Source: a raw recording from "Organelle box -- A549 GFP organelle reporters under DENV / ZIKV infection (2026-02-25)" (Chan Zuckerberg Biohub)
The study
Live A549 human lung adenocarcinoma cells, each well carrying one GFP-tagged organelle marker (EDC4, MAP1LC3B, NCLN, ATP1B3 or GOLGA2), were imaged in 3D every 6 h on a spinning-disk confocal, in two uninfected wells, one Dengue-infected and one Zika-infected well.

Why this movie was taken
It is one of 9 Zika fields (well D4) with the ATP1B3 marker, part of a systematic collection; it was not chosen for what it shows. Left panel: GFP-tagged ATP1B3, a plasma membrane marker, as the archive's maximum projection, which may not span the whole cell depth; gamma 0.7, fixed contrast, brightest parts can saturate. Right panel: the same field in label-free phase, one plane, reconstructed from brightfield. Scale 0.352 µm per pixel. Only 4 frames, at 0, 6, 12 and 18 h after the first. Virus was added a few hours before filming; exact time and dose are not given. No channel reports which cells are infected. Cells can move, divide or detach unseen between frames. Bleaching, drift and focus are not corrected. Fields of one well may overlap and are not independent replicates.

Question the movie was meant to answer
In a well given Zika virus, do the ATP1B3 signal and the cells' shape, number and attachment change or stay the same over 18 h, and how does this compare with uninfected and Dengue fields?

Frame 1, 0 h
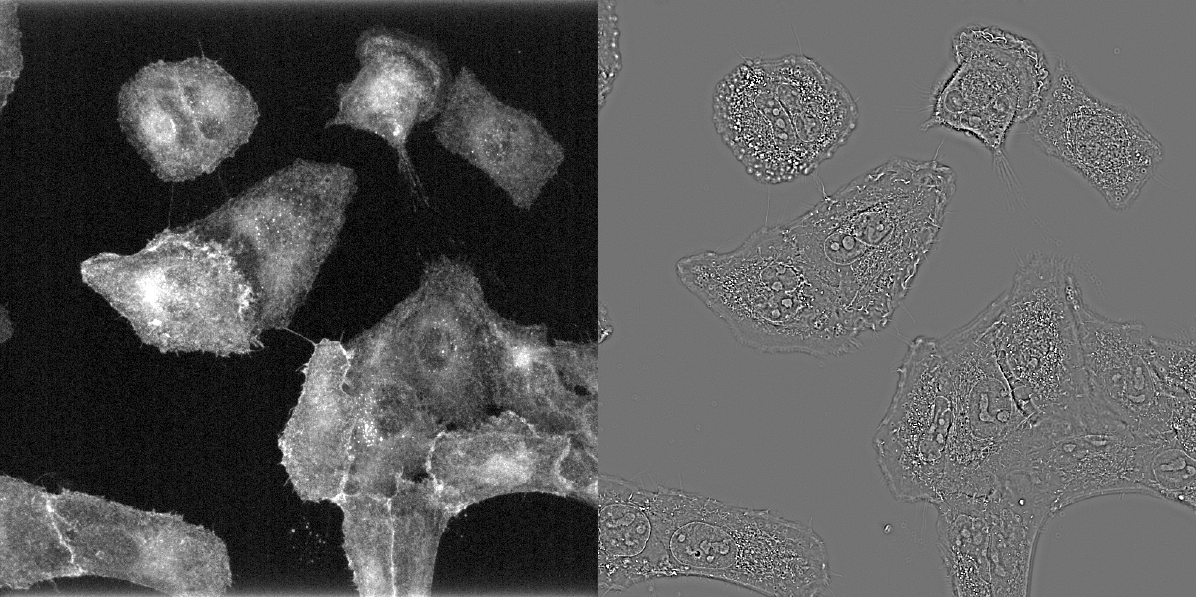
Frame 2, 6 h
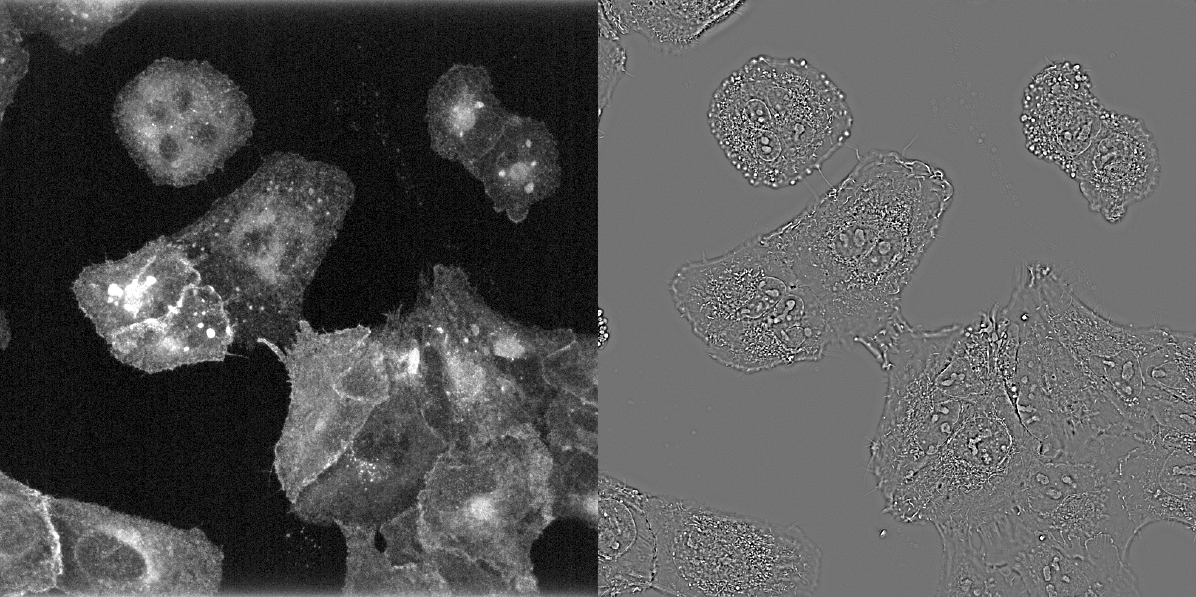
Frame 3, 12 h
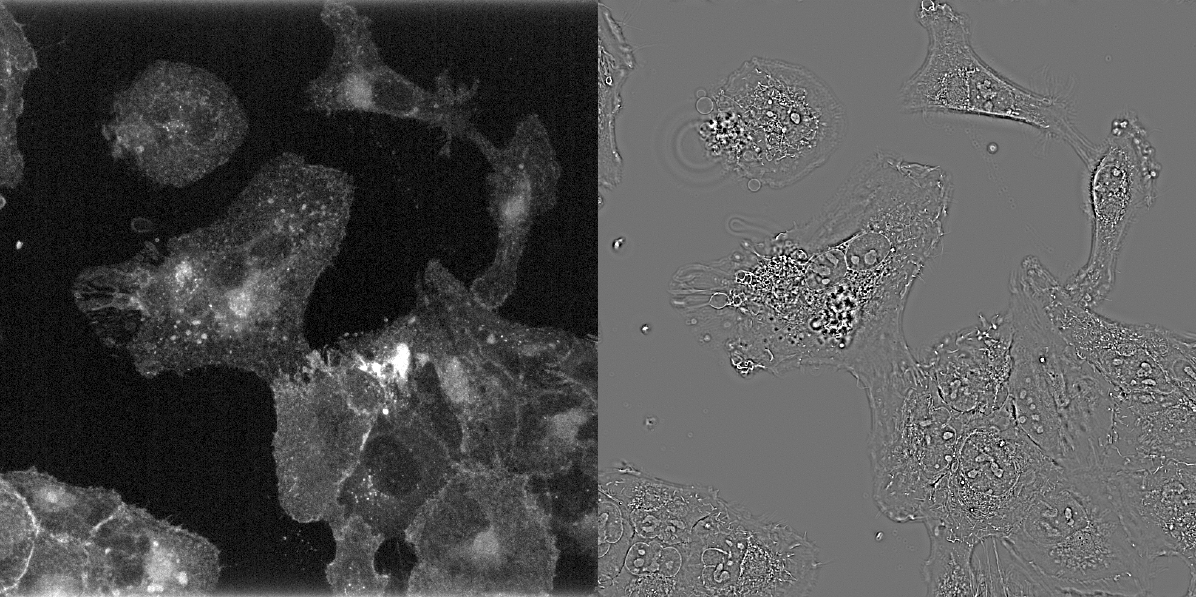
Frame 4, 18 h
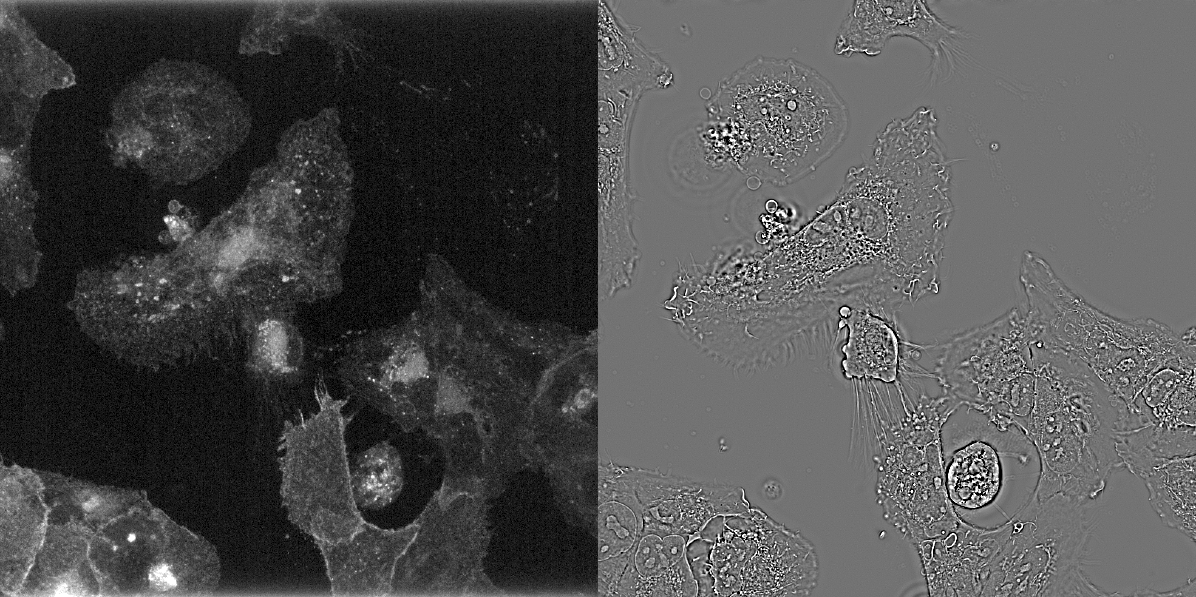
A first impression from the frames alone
ATP1B3 fading differs from cell to cell, and some healthy-looking cells lose signal while one neighbour island keeps it. Seen: several cells that stay attached and flat become much dimmer from 6 to 18 h, while the lower-left island keeps bright borders and bright internal pools. The earlier notes measured a loss of about 60% in median cell signal here against about 10% or less in uninfected fields. Bleaching at one fixed exposure should not spare one island. Established knowledge: late Zika infection can shut down host translation. Inference: unequal dimming could mark cells at different infection stages, but thinning, faster degradation or reporter silencing also fit. Lost pump would matter because cell volume and membrane potential depend on it.

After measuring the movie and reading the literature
Sodium-pump signal fades unevenly in Zika well
In all four virus-well fields examined, but neither of two uninfected fields, lung cells lost about half or more of their typical glowing sodium-pump signal over 18 hours, and in this field one island faded less than the other cells although only one of its cells kept nearly all of it; which cells were infected is unknown.

What decides the cause is missing: no channel marks infection, the projection may not span the cell, and endogenous pump was not stained. What follows concerns projected ATP1B3-GFP, a tagged sodium-pump subunit.

In this field the median over cells falls 232, 177, 105, 72 over 18 h at constant area. The same measure ends at 0.45, 0.58 and 0.50 of its start in two more Zika fields and one Dengue field, and at 1.06 and 0.95 in two uninfected fields. So 4 of 4 virus-well fields fade and 0 of 2 controls do, with one well per virus. Tile medians are less tidy: one control falls to 0.79.

Seven of 8 cells or patches that could be followed here fell below half. Six of 6 outside the lower-left island end at 0.21-0.43. The reader is right that this island fades less: its left-edge cell keeps 0.86 and two inner cells barely change from 12 to 18 h. The reader is wrong that the island as a whole keeps its signal: the outermost cell falls to 0.46-0.48 in its diffuse sheet while a perinuclear pool brightens. The shared border stays bright while the outer side of it dims.

Unequal fading is not specific. Tile p90/p10 goes 2.9 to 4.2 here and 3.5 to 5.9 in ZIKV_8, but 3.1 to 4.0 in a control and not at all in ZIKV_3 (2.9 to 3.0). The log spread rises as much or more in controls. What 0 of 9 followed control patches showed is a fall below half (0.64-1.63).

Bleaching is unlikely, since controls and an adjacent cell hold. Projection and thinning could have produced part of it: ZIKV_8's summed signal rises to 1.16 as cells cover more area. In the other three infected fields summed signal falls to 0.41, 0.61 and 0.72.

The best reading is infection-linked reporter loss, with unequal infection or stage as a plausible, untested reason for the differences. It is not surprising: ATP1B3 was already at 0.50 in Dengue-infected A549 (PMC3966871), and Zika lowers A549 synthesis with about half of live cells uninfected (PMC8265652). Arrest alone would need a half-life near 9 h. A resemblance of the pools to Zika-concentrated ER (PMC10754076) is only a lead. New, within ten searches, is the live course in a Zika well. Antigen and endogenous ATP1B3 staining with full-depth integration would decide it.

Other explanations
1. Bleaching, lamp or focus. Against: flat background and steady controls, and adjacent cells with 0.86 and about 0.47. A focus offset particular to one well is not excluded, though Zika and Dengue wells both fade. About 7% as main cause.

2. Projection and thinning. The archive's maximum projection may miss part of the cell and reports the brightest plane, so height changes could alter it without any protein loss. For: in ZIKV_8 area grows 0.60 to 0.95 and summed signal rises to 1.16 of its start; an uninfected large flat cell fell to 0.64. Against: summed signal falls to 0.41, 0.61 and 0.72 in the other three infected fields, and this field's area is flat; control fields also gain area without a matching fall. About 15% as main cause; probably contributes.

3. Ordinary cell-to-cell variation. For: tile unevenness also rises in both controls, and the spread of log values rises at least as much there (0.35 to 0.59 and 0.44 to 0.81; main 0.42 to 0.55). This can explain much of the inequality, not the deep loss.

4. High start. The main field begins brightest (232 against 156-200), so some regression is possible, but the other infected fields start within or near the control range and still fade.

5. Reporter silencing or GFP quenching with the pump intact: not excluded.

6. General dying: fits the mid island, fits the flat edge cell poorly.

7. Frame-edge effects: the best-preserved cell is cut by the frame. ZIKV_8's bright cell (0.98) lies inside, but is a single cell followed by eye.

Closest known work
NEAREST: PMC3966871 (passages opened). SILAC proteomics of A549 infected with Dengue-2, m.o.i. 5, 28 h: ATP1B3 ratio 0.50 (4 peptides), in a list of 44 proteins decreased more than 2-fold, a count that matches the nuclear fraction; the authors note membrane-protein carry-over into it. Same: cell line, protein, direction. Differs: Dengue not Zika, bulk, one fraction, proteomics done once. Left as new: a live time course, the Zika well, and cell-to-cell differences.

PMC8265652 (opened): Zika in A549, synthesis down 34, 64, 68% at 24, 48, 72 h; about half of live cells uninfected. No ATP1B3 in the passages read.

PMC5225315 (opened): host translation repressed by Dengue and Zika; single-cell puromycin loss shown for Dengue in Huh7. No pump in the passages read.

PMC11637433 (opened): host membrane-protein synthesis in Zika-infected HeLa; EGFR effects modest.

PMC10754076 (opened): Zika concentrates ER in perinuclear bodies by merging clusters. Resemblance to the pools here is a lead only.

PMC7363852 (opened): pump inhibitors block Zika; passages read do not report pump loss.

Abstract only: PMC7073107 (high CO2 retains pump beta subunit in ER); PMC9456234 (ATP1B3 nearly absent in Emc10-knockout sperm); PMC6521869 (Dengue and Zika NS4A/NS4B need the EMC).

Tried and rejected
1. Percentile background image: over-subtracts in the centre (87 at the compact pair, 48 at the mid upper cell, against 25-37 in empty patches). Its ratios for the compact pair (0.08) and mid upper cell (0.10) in a check were rejected for a check. The a check control and ZIKV_8 values used the same background; over-subtraction pushes ratios away from 1. If as much as 60 units too much was taken, ZIKV_8's dim group would be about 0.39 rather than 0.25 and its bright cell still about 0.99. Tile values share this flaw.
2. Small disc in the lower-left outer cell (0.19): rejected because it moves on and off the pool in the bright bottom strip; a check's 0.46 kept.
3. Bright-body area peaks at 6 h in all three Zika fields (4245, 4041, 5815 px against 2535, 1118, 760 at 0 h), but controls reach 1767 px and the main field ends below its start (1825), so only suggestive.
4. Tile unevenness as proof of two populations: fails, since controls also rise.
5. Automatic tracking not attempted (6 h gaps); identities in the mid and main islands are uncertain, and several outlines are patches, not whole cells.
6. Already-decoded folders beyond the five movies opened were not analysed.

